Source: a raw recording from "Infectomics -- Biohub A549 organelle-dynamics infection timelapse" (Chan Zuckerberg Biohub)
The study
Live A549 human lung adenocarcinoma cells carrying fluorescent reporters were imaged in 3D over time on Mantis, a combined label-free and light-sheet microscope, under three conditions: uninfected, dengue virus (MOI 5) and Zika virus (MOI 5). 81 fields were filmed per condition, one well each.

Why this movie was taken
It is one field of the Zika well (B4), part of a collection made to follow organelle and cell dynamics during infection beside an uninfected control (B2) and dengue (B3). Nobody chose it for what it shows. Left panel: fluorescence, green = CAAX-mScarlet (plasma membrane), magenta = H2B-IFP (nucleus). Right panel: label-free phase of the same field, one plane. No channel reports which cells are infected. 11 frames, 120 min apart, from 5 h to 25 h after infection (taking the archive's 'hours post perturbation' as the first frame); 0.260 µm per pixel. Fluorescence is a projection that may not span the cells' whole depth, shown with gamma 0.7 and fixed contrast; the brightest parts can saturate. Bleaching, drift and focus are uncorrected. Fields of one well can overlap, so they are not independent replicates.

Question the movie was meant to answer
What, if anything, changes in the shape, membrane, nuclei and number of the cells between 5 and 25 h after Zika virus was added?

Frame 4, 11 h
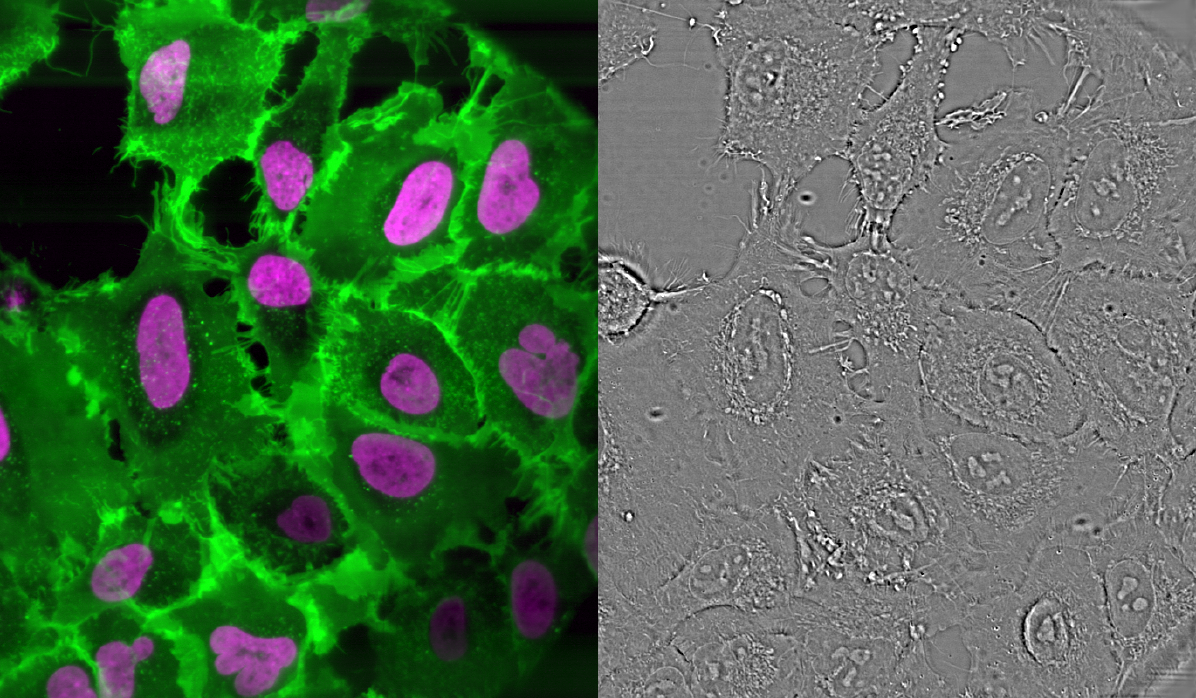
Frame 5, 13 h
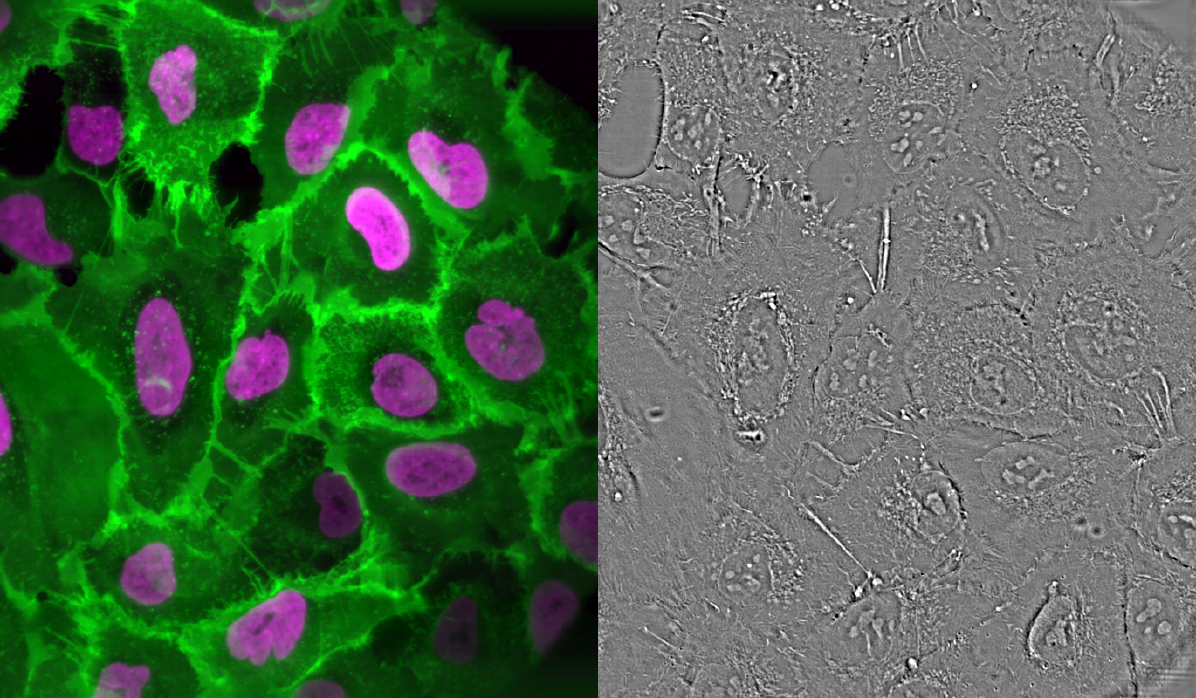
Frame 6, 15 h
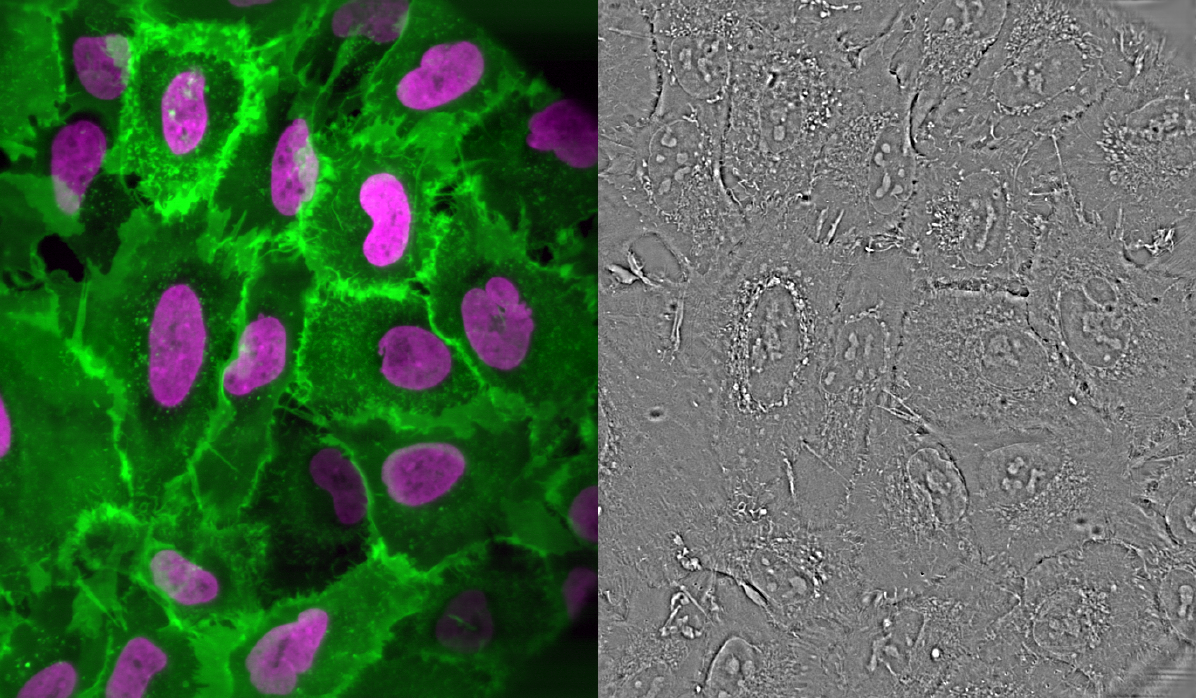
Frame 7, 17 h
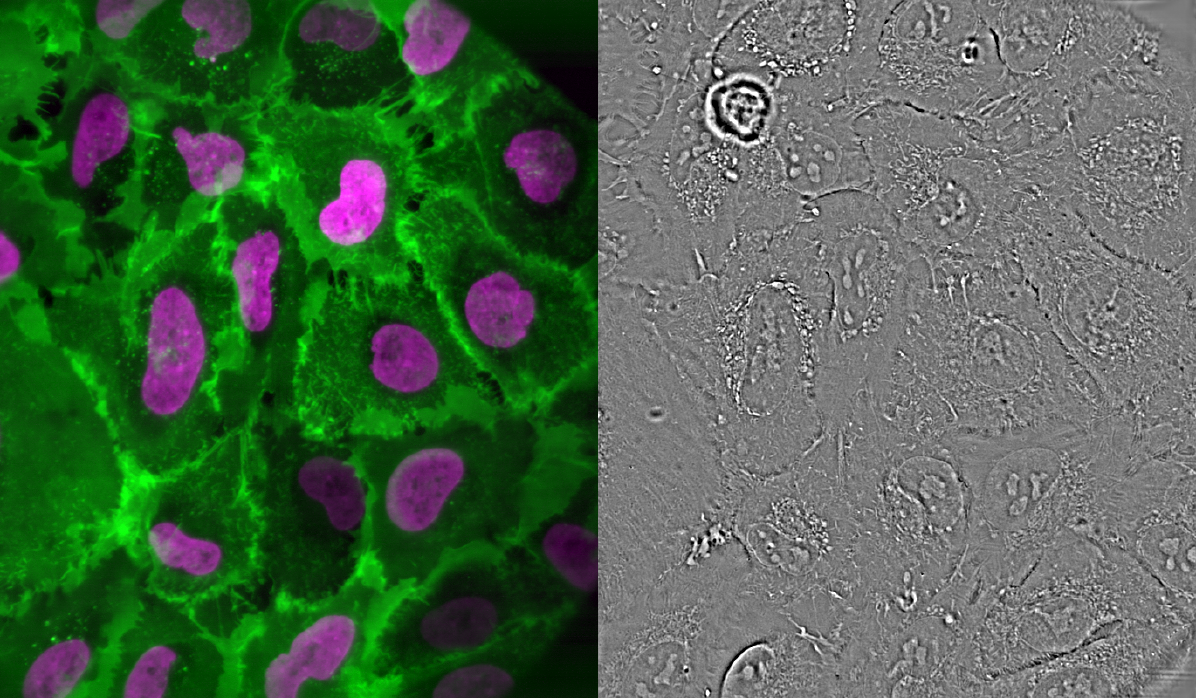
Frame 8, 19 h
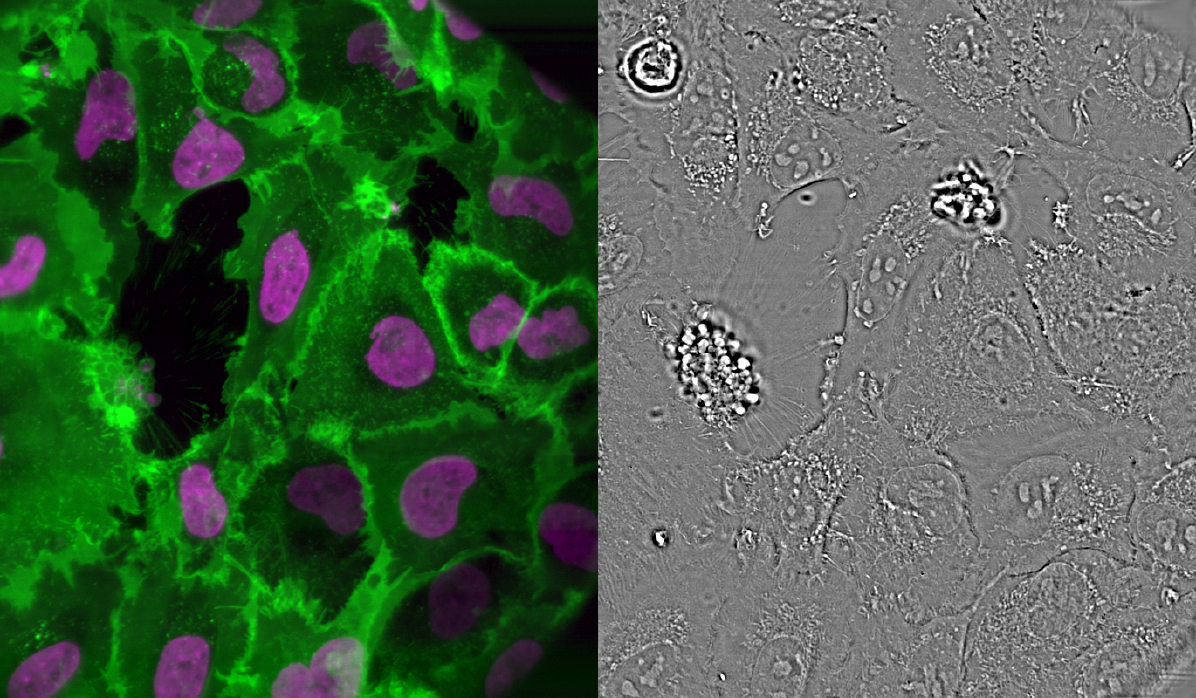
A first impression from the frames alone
A concave nucleus precedes loss in several cells, and in two it can be followed forming. The kidney-nucleus cell keeps a smooth oval nucleus through 15 h, bends it from 17 to 23 h, and has gone from its place by 25 h, leaving a fibre-crossed hole. The bright nucleus is oval at 11 h, bean-shaped at 13-15 h and sharply bent at 17 h, and that cell is a remnant at 19 h. The compact cell and the upper lobed-nucleus cell also carry indented nuclei before they are lost. In other work Zika builds a compact ER viroplasm beside the nucleus that typically bends it by 24 h in astrocytoma cells (PMC8699624). A convex-to-concave change hours before loss would make H2B shape a possible label-free sign of infection or impending death. Limits: there are few cells, the bright nucleus was probably notched at 5 h and its identity is uncertain from 7 to 9 h, the oval cell died with little bending, and crowding also bends nuclei.

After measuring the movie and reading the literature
Nuclei bend late here; death not predicted
In one field given Zika virus several nuclei bend around grainy cytoplasm from about 19 h, resembling a known effect of the virus, but the bending was no commoner in two other Zika fields than in uninfected ones, bent nuclei often survive, and some cells with smooth nuclei die.

The tests that would settle this could not be run: no channel shows virus, ER or vimentin, only a projection is available, and there is one well per condition. The tests that could be run came out largely against the stronger claims.

Two of the four named cells behave as described. The kidney nucleus holds a solidity of 0.98 from 5 to 17 h, falls to 0.92 by 23 h, and its cell is gone at 25 h, leaving fibres that run to a granular clump. The bright nucleus goes from 0.98 at 11 h to 0.92-0.94 at 15-17 h and is a remnant at 19 h; it was probably the smooth one of two bright neighbours, so the bend formed during filming. The compact cell dents while already contracting, and the upper lobed nucleus is cut by the border; neither shows an order of events.

Bending does not mark the cells that are lost. Of six losses that I saw, four were concave and two smooth, and at least four concave nuclei remain at 25 h. One of these, a crescent, was already indented at 17 h and reaches 0.68.

Within this field bending is more than background: 7/96 outlines below 0.93 at 5-17 h and 29/62 at 19-25 h. Raw fractions in the two other Zika fields (0.20, 0.34) also exceeded the uninfected ones (0.09-0.18), but that did not survive removal of touching nuclei, debris and a mitotic figure. At 21 and 25 h the counts are 12/31 in the main field, 5/24 and 5/27 in the other Zika fields, and 5/35, 2/28 and 5/27 in uninfected fields. Broad smooth concavities number 8, 1 and 0 against 0, 1 and 3. The scoring was not fully blind. The excess is therefore shown for one field only.

Phase images show granular cytoplasm in the dents, and in two nuclei a rounded body rimmed by granules. This fits published stained cells, in which the Zika viroplasm makes the nucleus concave and bean-like by 24 h, and the one-sided vesicle clusters reported in A549. That latter study says the clusters delay death pathways. But an uninfected nucleus here also comes to cup a granular patch, and another bends to a kidney round a smooth sphere and survives.

So the bends are real and, in this field, compatible with a known Zika effect; the viral cause is inferred, not shown. Nuclear shape alone is not, on this evidence, a sign of infection or of coming death.

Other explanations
1. Ordinary A549 plasticity, crowding, or the normal perinuclear organelle cluster: about 35%. For: uninfected fields have concave and lobed nuclei (12/90 at 21 and 25 h after cleaning), and one uninfected nucleus goes from smooth at 17 h to cupping granules at 21 h without loss. Against: 12/31 in the main field exceeds every other field, and 0.68 is far beyond the controls' clean single nuclei. Density was not matched; some control cells lie under neighbours.
2. Virus-independent body: an uninfected nucleus goes from smooth to kidney (0.86 at 25 h) round a growing smooth sphere and survives. Shows that concavity alone marks neither infection nor death. The main-movie dents hold granules, not such a sphere.
3. Crumpling as part of dying: about 10% overall, likely for the compact and upper lobed cells. Against for the kidney cell: spread and full-sized at 23 h.
4. Artefact: a 2D projection can turn tilt or folding of a nucleus into a dent, and 3D shape was not examined; bleaching dims nuclei and outlines. This could alter small solidity changes (0.02-0.04) but hardly the crescent or bean seen over several frames and also outlined in phase. Touching nuclei inflated raw counts, chiefly in other3 (4 of 9 low outlines false).
5. Field or well effect: one well per condition; not excluded.

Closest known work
Nearest, PMC8699624 (opened, passages): mature viroplasm in 79% of Zika-infected cells at 24 h, mostly toroidal, and 'the nucleus is typically distorted into a concave bean-like shape adjacent to the viroplasm'. Same: shape, place, time. Differs: virus and ER were stained; here live A549 with no marker. Left as possibly new: only the individual live time courses, and the death link, which fails here.
PMC13288479 (opened, passages): Zika replication vesicles cluster on one side of the nucleus in A549, in vimentin and microtubule cages, and this DELAYS death pathways. Same cell line; the passages read give no nuclear shape. Argues against the dent as a death signal.
PMC11647624 (not opened, abstract opening): vimentin gathers at nuclear concavities in uninfected breast cancer cells.
PMC6249643 (not opened, abstract opening): label-free virus cytopathic effects for vaccinia, herpes and rhinovirus.

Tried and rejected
Rejected: concavity as a predictor of death (4 concave losses, 2 smooth losses, at least 4 concave survivors). Rejected: my earlier reading that the late rise repeats in the other Zika fields; it vanished when false outlines were removed. Rejected: granules in the dent as specific to Zika. First segmentation split concave nuclei and was replaced; one script failed. Tests needed and not possible here: viral/ER/vimentin stain; 3D nuclear shape; tracking of all 81 fields per well with local density; replicate wells. Dengue not opened (limit of 5). No p value: repeated nuclei, one well per condition.

